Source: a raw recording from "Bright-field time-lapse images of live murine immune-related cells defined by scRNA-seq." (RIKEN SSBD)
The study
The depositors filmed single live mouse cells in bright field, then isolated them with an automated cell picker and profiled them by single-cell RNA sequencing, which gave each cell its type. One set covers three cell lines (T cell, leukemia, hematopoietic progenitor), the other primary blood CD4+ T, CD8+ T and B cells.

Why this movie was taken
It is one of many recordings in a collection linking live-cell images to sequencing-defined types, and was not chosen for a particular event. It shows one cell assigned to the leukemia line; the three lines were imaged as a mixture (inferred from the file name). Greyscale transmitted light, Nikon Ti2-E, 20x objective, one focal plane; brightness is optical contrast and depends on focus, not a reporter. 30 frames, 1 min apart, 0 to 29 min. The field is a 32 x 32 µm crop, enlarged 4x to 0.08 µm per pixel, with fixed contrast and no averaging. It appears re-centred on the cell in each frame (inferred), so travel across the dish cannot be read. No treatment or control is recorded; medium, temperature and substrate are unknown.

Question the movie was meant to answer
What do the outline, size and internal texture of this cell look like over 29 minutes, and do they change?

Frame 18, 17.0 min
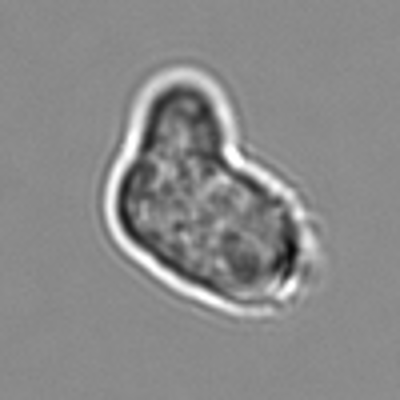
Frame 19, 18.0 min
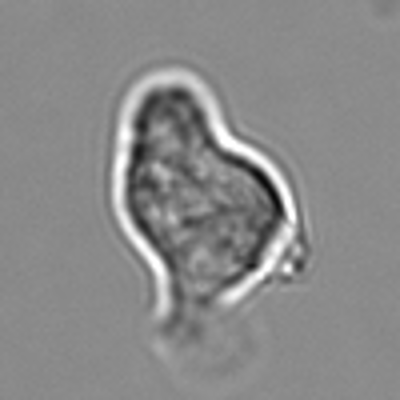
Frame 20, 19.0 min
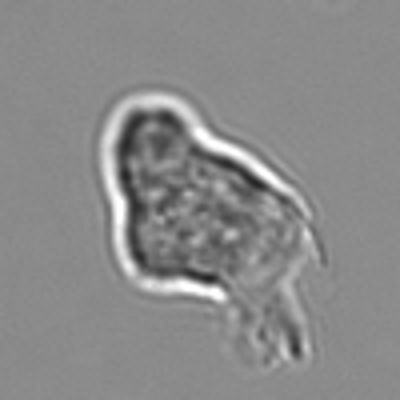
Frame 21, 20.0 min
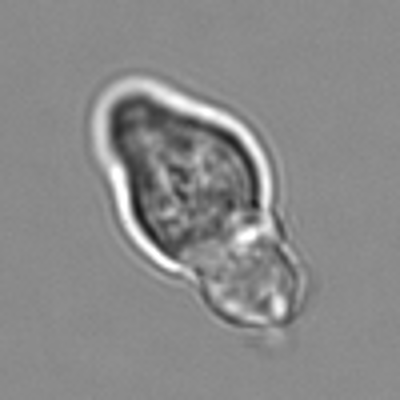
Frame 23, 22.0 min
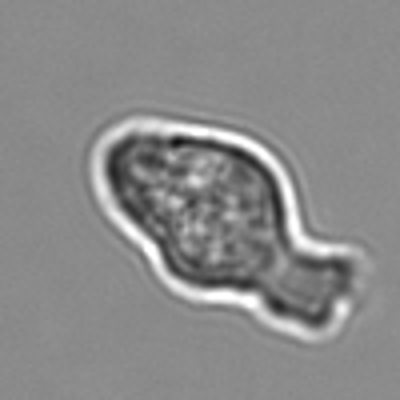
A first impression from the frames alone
A waist seems to move along the cell from the changing end toward the smooth end, in several episodes. Seen: concavities on one flank lie progressively nearer the smooth end. By rough eye estimate the distance from the smooth tip is about 8, 7 and 5-6 µm at 17, 18 and 19 min, then about 17-18 µm at 22-23 min (base of the clear process), 15 µm at 24 min and 8-9 µm at 25-26 min (the cleft). Two earlier sequences may run the same way: the notch at the wedge base (4 min) and the waist nearer the blunt end (5 min), and the streak with a bright point that lies successively closer to the blunt lobe's base at 0-2 min. The notes treat each as a separate transient squeeze. Known: crawling lymphocytes and other amoeboid cells can show constriction rings that form behind the front and stay nearly fixed to the dish, so they move rearward along the cell. Inference: if these concavities are the same waist followed over time, the changing end is the front and protrusion filling is the body flowing through a ring. Identity between frames is not proven at one frame per minute.

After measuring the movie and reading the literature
Pinches near one end of a deforming cell
In one mouse leukemia cell, pinched-in places twice came to lie nearer the cell's smooth end, but tests do not show that they are one moving ring or that they stay fixed to the dish; the simplest reading is separate notches on a cell whose rear is drawn in as it changes shape.

Tests against the finding come first. In frames 18-28, linked concavities on the inner flank move toward the smooth end in 8 links and away in 5; shuffling the frames gives as great a difference in 24% of cases, and as great a summed shift in 8.5%. The opposite flank shows no trend. Concavities as a population do not stay fixed in the registered frame: nearest matches are 3.95 µm there and 3.08 µm in the body frame (P=0.19). A simulated control with a quarter of concavities fixed was detected in 20 of 20 runs, so this negative carries weight, although one ring among many notches could escape it.

The reader's concavities are nevertheless there. One lies 8.1, 7.1 and 5.9 µm from the smooth tip at 17-19 min and 4.3 µm at 21 min, with no outline to trust at 20 min. A deep, one-sided cleft lies at 10.0, 10.6 and 6.5 µm at 25-27 min. The clear process's neck does not approach between 22 and 23 min. Of the steps in the chosen tracks, 6 of 8 go toward the smooth end, several by no more than the measuring uncertainty.

A faint background pattern allows travel to be read: 67 µm net, with an error of about 1 µm and at worst 3 µm. Travel points toward the changing end in 9 of 9 steps at 17-26 min, 6 of them above the worst error. The direction is opposite at 4-5 min, so the front is not always that end. Both later waists lag the centroid: 6.2 against 11.8 µm, and 4.0 against 5.9 µm. The smooth tip moves 11.2 and 12.9 µm, so the gap closes chiefly because that end is drawn in; in the last minutes the cell also rounds up. For 17-19 min alone, the tip gains only 1.2-2.8 µm.

Whether this is crawling is untested. The cell also moved while round, and a roundish progenitor cell in plate5_76 moved 223 µm almost straight, so passive drift is possible. Hand-placed tips, choice among dips and a single focal plane could have made the approach look tidier than it is.

I favour separate, brief narrowings on a deforming, travelling cell. No comparable series was seen in 0 of 5 other movies; four of these cells hardly travel. Rearward boundary features are known in Dictyostelium (PMC3305346) and fly fat body cells (PMC12148041). No source paper was found. Imaging every few seconds, with membrane and myosin markers, would decide.

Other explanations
1. Ring partly held at the dish, body passing through. For: waists lag the centroid in 2 of 2 later series; B barely moves in 1 step. Against: A moves 6.2 µm in 4 min, B 3.1 µm at 25-26 min, B is one-sided, pooled test negative with a working positive control. About 10%.

2. One curvature wave moving to the rear. For: 6 of 8 chosen steps, summed shift P=0.085. Against: P=0.24 for step count, A coexists with the leading neck, 22-23 and 25-26 min go the wrong way or stand still. A fast wave would not be resolved at 1 min. About 10%.

3. Rear-knob (uropod) neck absorbed into the body for A, bend hinge for B. A form of the best explanation; not separable here.

4. Passive drift, rolling or tumbling giving changing projections. For: motion during the round phase, plate5_76. Against: elongated shapes and clear processes are real deformations. About 15% as the main cause.

5. Image artefact: recentring cannot change arc distance. A single focal plane can: tilt, overlap or a defocused process may shift or create an apparent notch. Halo and 4x enlargement of 0.32 µm pixels limit position to roughly 0.5-1 µm (judgement). No averaging and no dropped frames are recorded, and registration closes in every frame, so a splice is unlikely. Hand-picked tips and excerpting of dips could have produced part of the monotonic impression.

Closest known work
Nearest opened: PMC3305346 (passages), boundary curvature in Dictyostelium: curvature peaks move rearward relative to the cell at 10.9 µm/min, stay put relative to the surface at the sides of adherent cells, and travel at about 35 µm/min without adhesion. Same: boundary features lag the body. Differs: convex peaks, 4 s sampling, many cells; here dips, one cell, 1 min, not shown to be fixed. Left as new: only an uncontrolled single example in a mouse leukemia cell.

PMC12148041 (passages): rearward actomyosin waves deform swimming fly fat body cells. Same: rearward deformation. Differs: labelled actin, in vivo, giant cells.

PMC3770602: abstract only, lateral projections in crawling and swimming Dictyostelium. PMC2895083 and PMC7499394: tried, not in the open collection. Classic lymphocyte constriction rings are recalled, not checked; a check found none.

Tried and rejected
Halo-following outline replaced by the dark inner edge. Frames 17 and 21 needed another mask and were left out of the pooled test; frame 21 does enter the track-order test. First registration range too small; widened. Dish-fixed population of concavities: not supported, with simulated positive control. Directed march by shuffled frame order: not significant. One continuous waist over 17-26 min: rejected. 'Other cells hardly travel': wrong for plate5_76; its first registration had range limits (closure 16 of 28) and was repeated with a wider range. Unresolved: whether the pattern belongs to camera, optics or dish, so stage drift may add to travel.

